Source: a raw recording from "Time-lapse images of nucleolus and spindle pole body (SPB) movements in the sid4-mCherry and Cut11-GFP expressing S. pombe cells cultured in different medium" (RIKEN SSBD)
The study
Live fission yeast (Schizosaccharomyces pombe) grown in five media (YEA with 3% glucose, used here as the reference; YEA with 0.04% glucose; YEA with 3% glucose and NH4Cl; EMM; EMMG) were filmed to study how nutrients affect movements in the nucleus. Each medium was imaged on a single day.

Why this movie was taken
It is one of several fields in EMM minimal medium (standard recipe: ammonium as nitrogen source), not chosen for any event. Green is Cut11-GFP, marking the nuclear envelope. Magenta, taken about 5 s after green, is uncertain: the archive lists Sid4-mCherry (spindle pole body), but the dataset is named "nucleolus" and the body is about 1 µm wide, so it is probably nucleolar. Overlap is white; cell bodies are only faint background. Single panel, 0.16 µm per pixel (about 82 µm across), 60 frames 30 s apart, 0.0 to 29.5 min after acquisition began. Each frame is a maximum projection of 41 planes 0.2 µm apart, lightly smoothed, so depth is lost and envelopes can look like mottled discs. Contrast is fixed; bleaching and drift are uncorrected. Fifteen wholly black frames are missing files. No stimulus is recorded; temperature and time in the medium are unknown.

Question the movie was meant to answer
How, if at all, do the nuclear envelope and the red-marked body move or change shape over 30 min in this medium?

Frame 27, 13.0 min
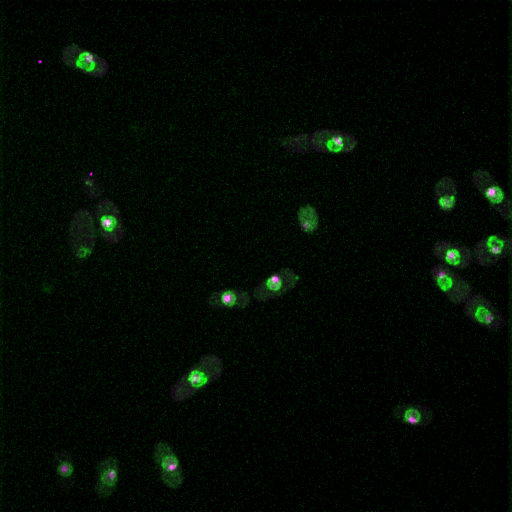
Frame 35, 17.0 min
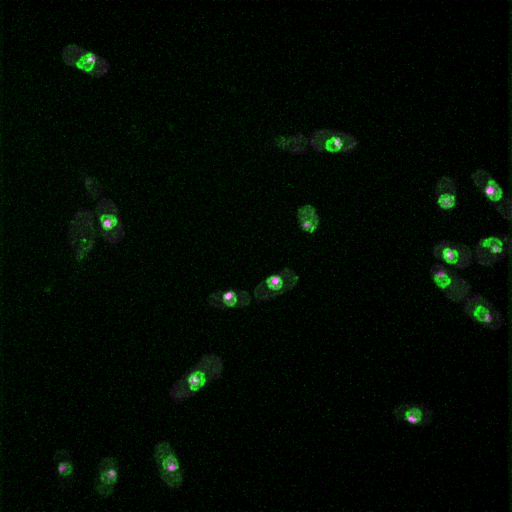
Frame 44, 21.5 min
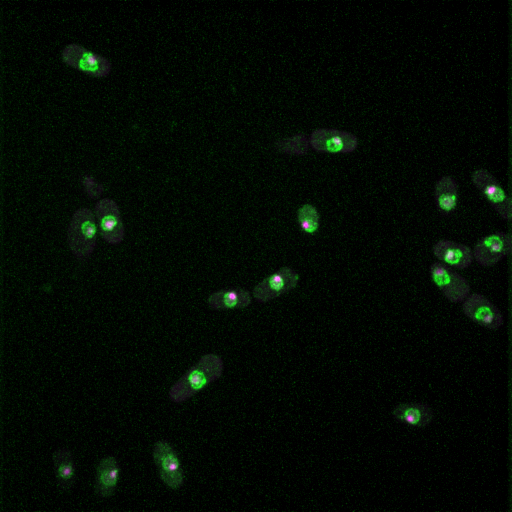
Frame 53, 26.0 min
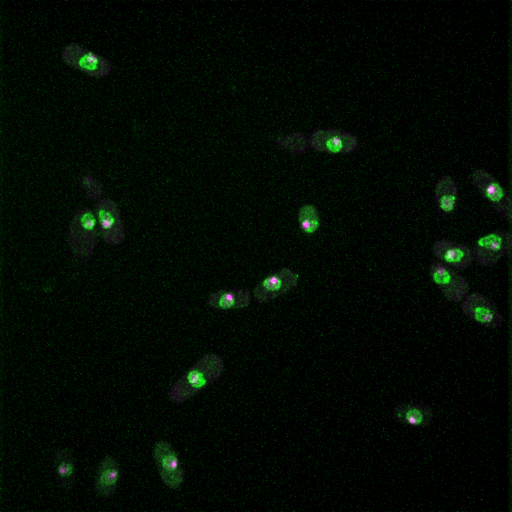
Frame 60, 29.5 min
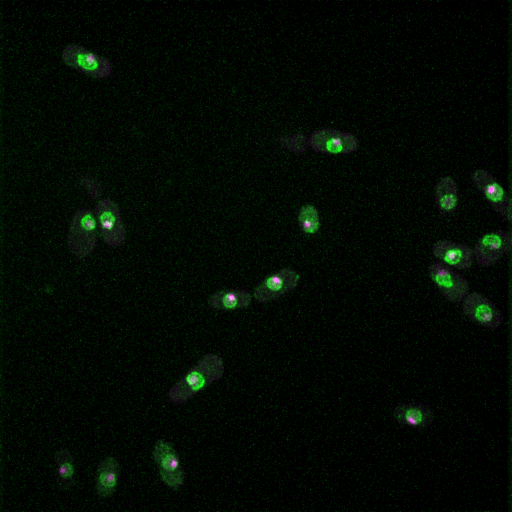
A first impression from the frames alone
One nucleus crosses most of its cell, passes the middle and parks near the opposite end. Seen: a Cut11 patch rests at the lower end through 16.0 min and spreads upward at 17.0. By 21.5 it is a complete rounded envelope with its probable nucleolus, and it continues to near the upper end by 26.0, while the cell outline barely moves. The earlier notes put this at about 0.6 µm/min up to 21.5 min, slowing afterwards. Most other nuclei stay within about 1 µm. Simple microtubule centring predicts a stop at the middle, so the overshoot is the unusual part. Inference: unbalanced microtubule pushing, loss of an anchor at the starting end, or a sloped cell in which the apparent middle is not the true one.

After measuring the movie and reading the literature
Probably a dividing nucleus, half out of depth
One nucleus seems to cross its cell, but the cell slopes out of the imaged depth and what we see is more probably one daughter of an ordinary nuclear division running to its end of the cell, although the sister nucleus and the bridge between the two were not seen.

First, what is missing. The sister nucleus, far cell half, spindle and septum were not seen, and the unprojected stacks that would settle this are not available. One test came out against my reading: no envelope bridge trails the moving nucleus in 13 of 13 frames (0.06-0.11 of envelope peak), whereas 3 of 3 control divisions show one (0.29-1.13) until it breaks.

What is seen, in one cell: a Cut11-GFP body leaves the lower end after 16 min, moves about 5 um at 0.62 then 0.25 um/min and parks 2 um from the upper tip. The tip stays fixed and drift is negligible. So the motion is real.

The claim that a whole nucleus crosses a whole cell is not supported. Within 4 min of the start a complete 3.07 um nucleus shrinks to a cap, loses its red body, and the lower cell edge retreats: that end has left the imaged depth. Tip to nucleus is 6.6 um, so the cell is about 13 um long if the nucleus was central, near the published division length of 13.3 um. The apparent lower end is then the middle.

The best reading, at about 75%, is anaphase: one daughter running from the middle to its own end. For it: a waisted 4.0 um envelope at 17.0 min (one noisy frame); leftover signal at the old site in 4 of 5 frames; and a diameter ratio of 0.85, outside the 0.92-1.05 of 9 other nuclei. Control divisions travel 4.5-5 um per pole, peak at 0.47-0.60 um/min, and 2 of 3 then slow.

Against it, besides the bridge: the green sum (ratio 0.82) falls no more than in other nuclei (0.74-1.01); the size drop is weaker than in two control divisions; and the speed is above 3 of 3 controls. The trailing red body (10 of 10 frames) was already on that side (2 of 2), so it is not evidence. Truncation of the early nucleus and a bridge below the stack could explain the first two and the bridge, but that is inference.

An undivided interphase crossing stays possible (about 9%); it would be some 50 times faster than the 12 nm/min net movement reported. Tilt or sliding of the cell (about 10%) struggles with the fixed outline. Cause is untested throughout.

The record reports no events and no paper was found. The nearest opened paper, PMC1993828, describes this sequence of nuclear shapes. If division is right, nothing is new.

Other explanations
(a) Undivided interphase nucleus crossing the cell (first reader): about 0.09. For: no bridge (13 of 13 frames), green sum unchanged relative to other nuclei, red body on the same side before and after. Against: diameter ratio 0.85 outside 9 of 9 others, waisted 4.0 um form, residual tail, about 50 times the ~12 nm/min net interphase movement in PMC8015250. Its causes (microtubule pushing, lost anchor) are untested: no microtubule marker, no drug.
(b) Cell tilt, roll or sliding through the stack with no movement inside the cell: about 0.10. For: depth loss certainly occurs at the lower end in 0-4 min. Against: upper tip fixed (SD 0.11 um) and lower visible edge within 254-259 px after 1.5 min during a 5 um move. A fixed outline could arise only if both ends were cut off by the stack, which needs a cell well over 15 um long (inference).
(c) Nucleus of an overlying cell entering the depth: about 0.04. For: the arriving nucleus differs in size and green appears at two places at 17.0-17.5 min. Against: path continuous with the old patch; no new outline.
(d) Mitotic displacement without division, as in arrested mutants (PMC7814194): about 0.02. Against: no mutation recorded.

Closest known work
Nearest: PMC1993828 (opened, passages): the fission-yeast nucleus goes from sphere to oval, peanut, dumbbell and two daughters; pre/post diameter ratio 1.27; spindle 12-15 um. Same: waisted form, smaller later nucleus. Differs: both daughters in view there. Nothing is left as new if the division reading is right.
PMC6391065 (opened, passages): anaphase B speed scales with cell size; wild-type division length 13.3 +/- 0.7 um; upper limit about 1.1-1.2 um/min. Differs: labelled spindle, both poles.
PMC8015250 (opened, passages): interphase microtubule-independent movement, about 12 nm/min net towards the growing tip; far slower.
PMC7814194 (opened, passages): nucleus displaced to one end in mitotically arrested mutants; differs because nuclei there fail to divide.

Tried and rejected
Drift: at most about 1 px after 2.5 min. Splicing: black frames are missing time points, path continuous. Display scaling: diameters at 40% of local peak on gamma-corrected values. Projection: the motion cannot come from projection alone with a fixed outline, but loss of depth could and probably did make half a cell look whole and hide a sister; it may also shrink the early nucleus and hide the bridge. Control speeds: first run mis-paired neighbours, replaced by red-body tracking with a neighbour mask. Two arguments of my earlier version are withdrawn as evidence: trailing red body (same side at the start) and green-sum fall (within the range of other nuclei). The bridge test does find bridges in 3 of 3 controls, so its negative in the target counts. YEA7 C mother and daughter sizes were not read out (output cut).

